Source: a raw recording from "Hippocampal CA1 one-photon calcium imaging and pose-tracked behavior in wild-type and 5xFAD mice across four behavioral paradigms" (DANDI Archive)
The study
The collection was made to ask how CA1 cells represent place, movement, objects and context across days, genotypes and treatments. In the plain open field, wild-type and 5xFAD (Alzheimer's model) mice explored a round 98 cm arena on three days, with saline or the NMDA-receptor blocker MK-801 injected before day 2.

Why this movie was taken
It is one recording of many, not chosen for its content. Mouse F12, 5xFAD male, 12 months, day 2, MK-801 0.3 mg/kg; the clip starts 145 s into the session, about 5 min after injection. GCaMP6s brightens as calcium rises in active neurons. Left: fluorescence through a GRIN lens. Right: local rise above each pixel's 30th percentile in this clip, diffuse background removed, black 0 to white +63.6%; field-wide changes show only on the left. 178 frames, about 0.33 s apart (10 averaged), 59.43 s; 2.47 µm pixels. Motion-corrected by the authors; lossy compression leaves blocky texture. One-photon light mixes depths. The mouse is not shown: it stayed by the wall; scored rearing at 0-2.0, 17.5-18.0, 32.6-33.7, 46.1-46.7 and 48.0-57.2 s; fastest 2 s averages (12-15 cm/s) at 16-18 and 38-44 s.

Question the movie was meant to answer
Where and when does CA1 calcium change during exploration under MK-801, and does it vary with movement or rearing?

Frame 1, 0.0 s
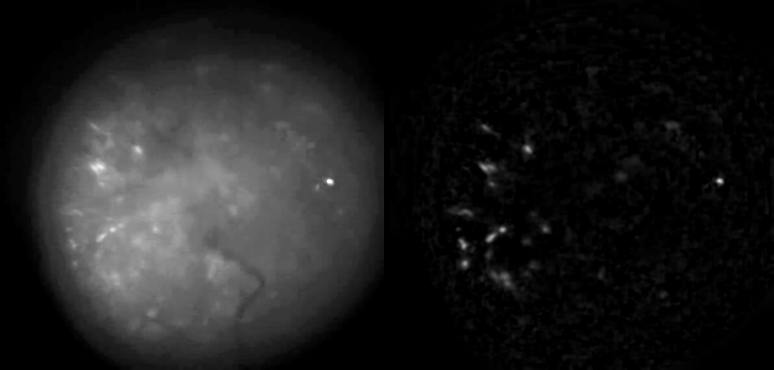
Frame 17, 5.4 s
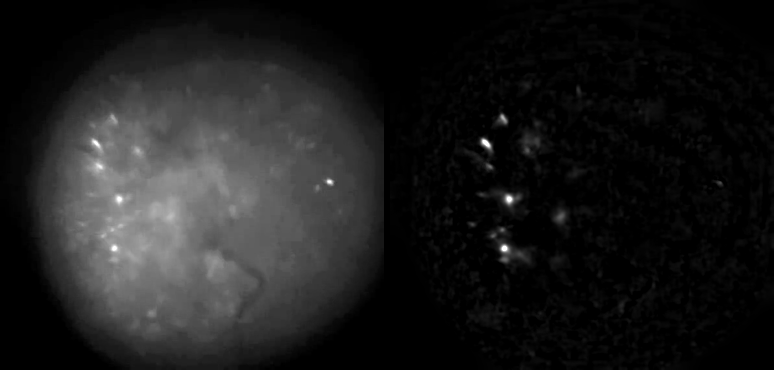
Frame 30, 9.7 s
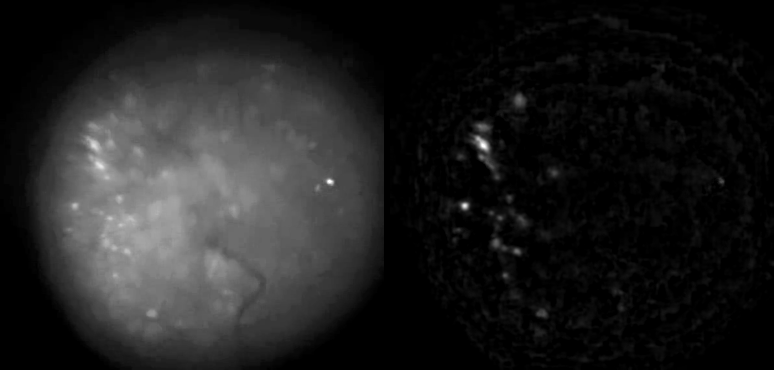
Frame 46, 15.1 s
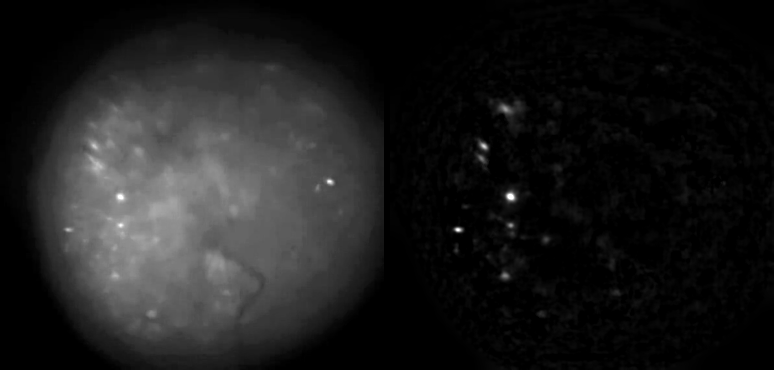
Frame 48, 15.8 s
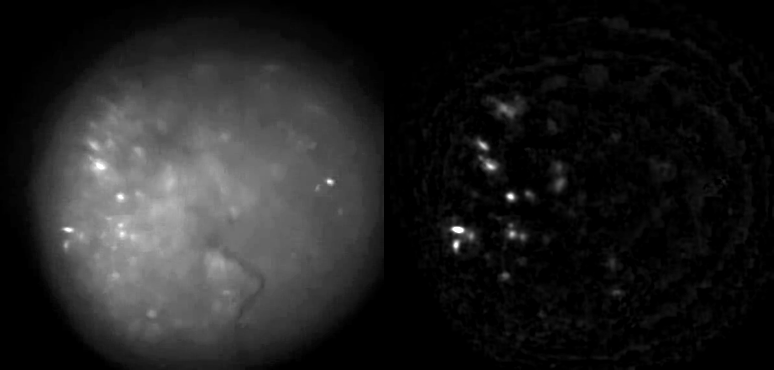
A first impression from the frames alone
The opening activity pattern seems to return near 20-23.5 s and partly near 42 s. Seen in frames: at 0.0 s the active sites include the inner-border cell, the streak-bearing body, the curved-row beads, the lower outer-margin cells, the solitary cell toward the centre and the isolated source. Most are active again between 20.1 and 23.5 s. Several (inner-border cell, curved-row beads, solitary cell, with the isolated source beginning a bout) are active again at 42.3 s. The patterns between these times look different. The notes describe steady turnover and one recurring trio, but not a field-spanning set that comes back. Inference: this could be one ensemble re-entered with a place along the wall, a heading or a network state. It spans cells too far apart for light spread. Matching by eye over about 20 sites is weak, and some curved-row beads are active often.

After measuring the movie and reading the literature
A hippocampal activity sequence returns, in order, within seconds
In one 5xFAD mouse minutes after an NMDA-blocker injection, 13 of the 15 hippocampal sites active at the start of a one-minute clip were active again about 20 seconds later, and the activity then moved on in the same order; this would fit cells that mark places, but the mouse's position was not available to test it.

The cause of this recurrence is untested: the mouse's position and heading were not available. Also against a wide claim, 0 of 4 other mice recurred above their nulls and distance walked explains the pattern no better than time.

Hippocampal CA1 cells that mark places should form the same active set whenever the animal returns, and neighbouring places should follow in order. The first reader saw by eye that the opening set seemed to return near 20-23.5 s and partly near 42 s. This holds. Of 15 sites active at the opening, 13 are active again at 20-23.5 s, against 2.9 expected. Over 89 sites the correlation is 0.50, above all 2000 shifted controls, and is the strongest recurrence in the clip. Each half of the field shows it alone, and it survives thinning, shifting neighbourhoods as units, and regression of glow and motion. The 42 s return (9 of 15 sites) is weak, 0.26 falling to 0.085 after that regression.

More than a snapshot returns. Activity from 0 to about 10 s runs on in the same order from about 20 to 32 s (rho 0.74, 44 sites; 0.79 after glow regression). Leaving out the opening block it is still ordered (0.59, 28 sites, p = 0.005), though the upper half alone is not significant (13 sites, p = 0.26). The second run is about 1.4 times slower. Its pace is near one to one with distance (0.98), but randomly reordered speeds come within 0.15 of that in 20% of cases, so I do not count this as evidence for place. An apparent reversal at 37-48 s fails the cell-order tests.

The same mouse's drug-free clip next day shows the same field. The opening and the 20-23.5 s patterns both match its population best at 52.8 s, beyond any permutation and after glow regression. The two matches are not independent. Displaced sampling abolishes them.

Processing is an unlikely cause: left-panel traces agree, and averaging over 0.33 s cannot create a return 20 s later. Axial focus was not measured.

Place or place-by-direction re-entry remains most likely (about 65%, inferred); heading or circling and a stretched internal sequence stay open. Recurring CA1 states that trace a path are known (PMC8775446, opened). What is left as new is one old 5xFAD mouse showing this minutes after MK-801, a drug reported to lower map correlation between trials (PMC11592077, opened). Preservation cannot be claimed from one mouse without a saline arm. The full tracking would decide it.

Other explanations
1. Repeated heading, turning or circling state (perhaps under MK-801), about 17%. For: no position data; a 138 cm loop would suit circling. Against: match on the drug-free day, though heading cells could match too. Not excluded.
2. Internally generated or elapsed-time sequence, about 12%. For: time fits the two runs as well as distance does. Against: the second run is about 1.4 times slower (bootstrap 1.28-1.63), so a fixed clock is unlikely, but a stretched sequence is not.
3. Rearing or speed state, about 3%. The opening 0-2 s is a scored rear, but 20-23.5 s is not, and the long rear at 48-57 s does not resemble the opening (about -0.2).
4. Imaging cause (glow, light spread, focus, motion), about 2%. Residual shifts about 0.1 px; the main return survives regression, thinning, split halves and neighbourhood shifts. No repeated frames. Much of the 42 s similarity does go with glow or motion. Axial focus was not measured directly.
5. Chance, about 1%: rejected by shifted traces.

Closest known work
PMC8775446 (opened), the nearest: miniscope CA1 imaging on a 50 cm circular track; place cells, and population activity alone recovers the track's geometry; maps retained or remapped over days. Same: recurring population states. Differs: behaviour known, O-track, no 5xFAD, no MK-801. Left as new: only that an ordered recurrence is visible in one old 5xFAD mouse minutes after MK-801.
PMC11592077 (opened): CA1 miniscope imaging in an open field with MK-801 0.2 mg/kg; pair correlations rose and spatial correlation between trials fell to -0.094. Same: drug, region, method. Differs: C57BL/6 mice, whole-trial maps, not within-minute recurrence; no direct contradiction.
PMC3950493 (abstract only): MK-801 impairs cognitive coordination and the contextual specificity of gene expression in rats.
PMC13558906 (abstract only): young 5xFAD mice have intact global spatial encoding with task-related deficits, head-fixed.
PMC9065029 (abstract only): CA1 context code preserved over a month despite drift.

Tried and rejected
- Chance, glow, lateral motion, neighbour light spread and repeated frames as causes of the main return: rejected.
- Distance scaling as evidence for place: I withdrew it. The rounded speeds allow slope 0.90-1.06, but reordered speeds often give a similar slope and time fits as well.
- Reversed cell order at 38-48 s: not established (p = 0.25, 0.19). The 0-11 v 11-20 s order, -0.83, is at the edge of a null already negative for adjoining windows.
- Order within the first 3.3 s alone: uninformative.
- Order of the later part in the upper half alone: not significant (n = 13, p = 0.26).
- Unit distance slope across days: not found.
- Control: moving the day-3 sampling by 12-20 px removes the match (0.15-0.20 against 0.34).
- Other mice: 0 of 4.
- Projection and averaging: sites were picked from the right panel, which is thresholded at each pixel's 30th percentile, but the result holds in left-panel traces. Averaging 10 raw frames blurs order finer than about 0.3 s and cannot create a return 20 s later. The excerpt was not chosen for content, but one minute limits how many visits can be seen.
- Treatment or genotype effect: not testable here.

